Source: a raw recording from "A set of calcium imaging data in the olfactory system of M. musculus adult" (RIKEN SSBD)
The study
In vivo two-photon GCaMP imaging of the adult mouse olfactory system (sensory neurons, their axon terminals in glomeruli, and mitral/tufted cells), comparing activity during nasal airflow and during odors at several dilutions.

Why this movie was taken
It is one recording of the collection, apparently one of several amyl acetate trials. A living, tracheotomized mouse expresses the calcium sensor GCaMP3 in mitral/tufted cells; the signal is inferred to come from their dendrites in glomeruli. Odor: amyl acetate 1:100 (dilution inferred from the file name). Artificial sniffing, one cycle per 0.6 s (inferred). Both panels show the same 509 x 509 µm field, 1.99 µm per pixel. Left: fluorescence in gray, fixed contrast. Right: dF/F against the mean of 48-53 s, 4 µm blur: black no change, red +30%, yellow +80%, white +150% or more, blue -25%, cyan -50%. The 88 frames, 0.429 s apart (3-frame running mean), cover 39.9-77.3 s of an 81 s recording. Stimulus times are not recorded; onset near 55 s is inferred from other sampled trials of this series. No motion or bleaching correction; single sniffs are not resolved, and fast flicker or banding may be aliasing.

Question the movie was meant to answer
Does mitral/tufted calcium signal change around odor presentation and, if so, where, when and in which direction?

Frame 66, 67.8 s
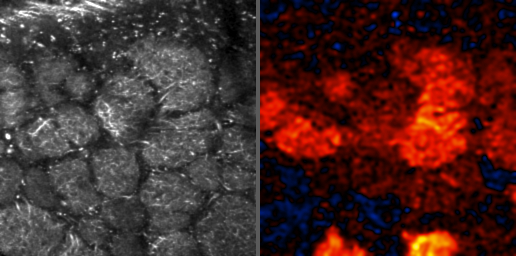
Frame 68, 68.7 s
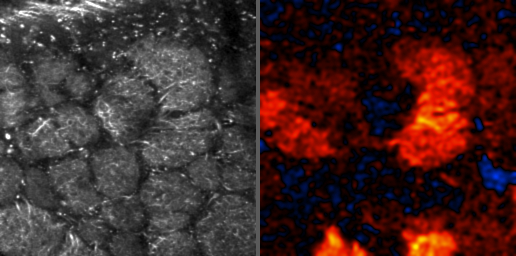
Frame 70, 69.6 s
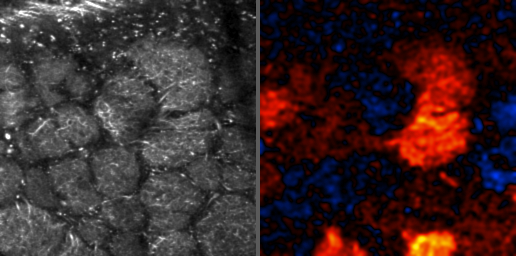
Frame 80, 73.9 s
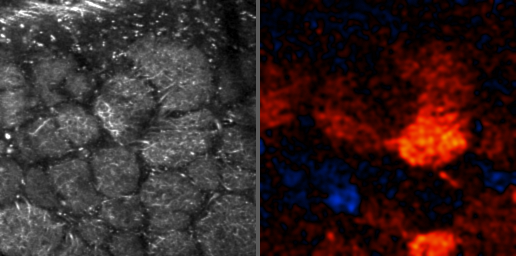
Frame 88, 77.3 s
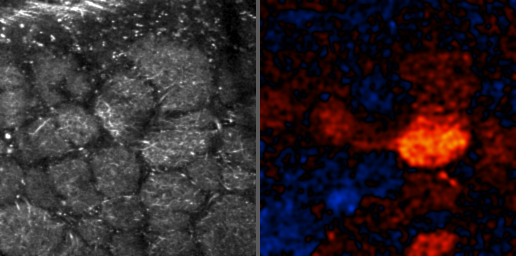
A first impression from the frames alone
A single short process stays active for about 10 s after the tuft it lies on has gone quiet. Seen: when the surrounding round tuft returns to reference near 67.8 s, a thin rod a few tens of micrometres long stands out and remains to 77.3 s with little obvious decay, while most other responses wane. A bright spot sits at about the same place inside the active tuft at 57.5-58.0 s, so it may have been strongly driven from the start. The notes do not mention it. Inference: it could be one dendrite with private persistent activity or slow calcium clearance, or a dendrite of the persistently active neighbour passing along the rim.

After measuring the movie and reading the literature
A neighbour's dendrite may cross a quiet glomerulus's edge
In three of three repeat films of one field in what appears to be one mouse, a thin process on the edge of a smell-processing unit stayed lit for about 10 seconds after that unit went quiet, with timing that mostly matches the still-active unit next door, although no physical link between them was seen.

The tests that would settle this, a z-stack or sparse labelling, cannot be run here, and no link is visible across the 16-20 um between the process and the glomerulus it seems to belong to. What follows is one process in one field, in three repeat films of apparently one mouse.

Mitral and tufted cells usually send one dendrite to one glomerulus, so dendrites within a glomerulus might be expected to rise and fall together. The first reader noticed a short process that stayed lit after the round tuft beneath it went quiet.

The process is real: an oblique rod about 36-40 um long at the tuft's upper right rim, visible in the raw gray panel as two spots, and present in 3 of 3 films. After 68 s the tuft sits at +3 to +6% while the rod holds +42 to +51% to the end of the excerpt. None of 240 equal rods placed across the tuft exceeded +6%. Drift is at most 0.15 pixel. Averaging and display do not explain it.

Whose process is it? The glomerulus above has a distinctive response: a peak, a plateau, then a renewed rise to about 74 s, while the strip and bottom glomerulus decline. With local background removed, the rod matches that neighbour at 0.96-0.97 in each of 3 films, and 0.70-0.78 from 58 s. Tuft plus neighbour explains 99% of its variance, against 90% with the strip or bottom glomerulus instead. Of 1,050 places, 14 of the 14 best matches lie in or on the border of the neighbour. A stricter search in each film put 7-10 of the top 10 inside it. The upper spot rises again after 69 s in 3 of 3 films, which slow calcium clearance cannot do.

Not everything agrees. The lower spot rises in 2 of 3 films and matches the neighbour poorly on its own, at 0.53 after 67 s. Using only the time after 67 s, single films sometimes prefer another place: one far away for the upper spot in one film, the tuft's left edge in another. Trial-to-trial fluctuations do not single out the neighbour.

I hold at about 78% that the rod is a neighbour's process passing the rim. A tuft cell with its own persistence, a cell joining both glomeruli, or another out-of-plane cell remain possible. Lasting, glomerulus-specific responses are reported; the source paper was not available. The practical point is a caution: a tuft-shaped region may include a process that does not behave like the tuft.

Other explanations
1. A dendrite of the tuft's own cell with private persistence or slow calcium clearance, about 9%. Against: the upper spot rises again in 3 of 3 movies, which simple clearance cannot do. For: the lower spot is flat in 1 of 3 movies and matches the neighbour poorly. Sister mitral/tufted cells can differ.
2. A process of another cell or an out-of-plane glomerulus with a similar waveform, about 11%. For: a distant place near (78,116-122) matches the upper spot as well after 67 s in 1 of 3 movies. Untestable without a z-stack; the two spots might even be two different processes.
3. Resting-bright fibre moved by drift, about 1%: drift at most 0.15 px, no paired edges, 3 of 3 movies.
4. Blur or scatter from the neighbour, about 1%: late dF falls to 0.005 in the gap and rises to 0.133 at the rod.

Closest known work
Nearest for the activity: PMC8059884 (opened in passages). Glutamate and calcium imaging on mitral/tufted dendrites; glomeruli differ in their time courses, repeatably, some returning slowly after odor offset. Same: lasting, glomerulus-specific responses. Differs: the passages read use glomerular ROIs or signal along dendrites, and none describes a process outside its glomerulus keeping a different time course from its surroundings.
Nearest for the anatomy: PMC7485133 (opened in passages), review: one primary dendrite to one glomerulus; external tufted cells generally uni-glomerular with a small di-glomerular subset. No activity of a stray process.
PMC5890244 (opened in passages): sister mitral/tufted cells can respond differently; spike recordings, first sniff only.
PMC3578271 (opened in passages): OFF responses in juxtaglomerular neurons, including to isoamyl acetate; cell bodies, other dyes.
PMC6325062 (opened in passages): mitral primary dendrites connect to the nearest glomerulus; anatomy.
PMC6096045 (opened, the words sought gave no match).
Patterson 2013 (odor afterimage, PMC3761593) and Matsumoto 2009 (persistent mitral discharge): seen only as references in PMC8059884, not opened.
What is left as new: one example of one process, in one field.

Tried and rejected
Drift or resting-bright fibre: rejected. Chance bright pixels in the tuft: rejected, 0 of 240 placed rods. Strip, bottom or left-edge glomerulus as source: poorer fits and opposite late waveforms in the mean. Tests that did not discriminate: trial-to-trial deviation correlations; correlations over frames 67-76, where tuft and suppressed region also correlate; the grid limited to after 67 s in single movies, which picked the neighbour in only some cases. The lower spot alone is inconclusive. My earlier statement that the whole rod clearly dips and rises in the main movie was too strong; it holds for the upper spot.

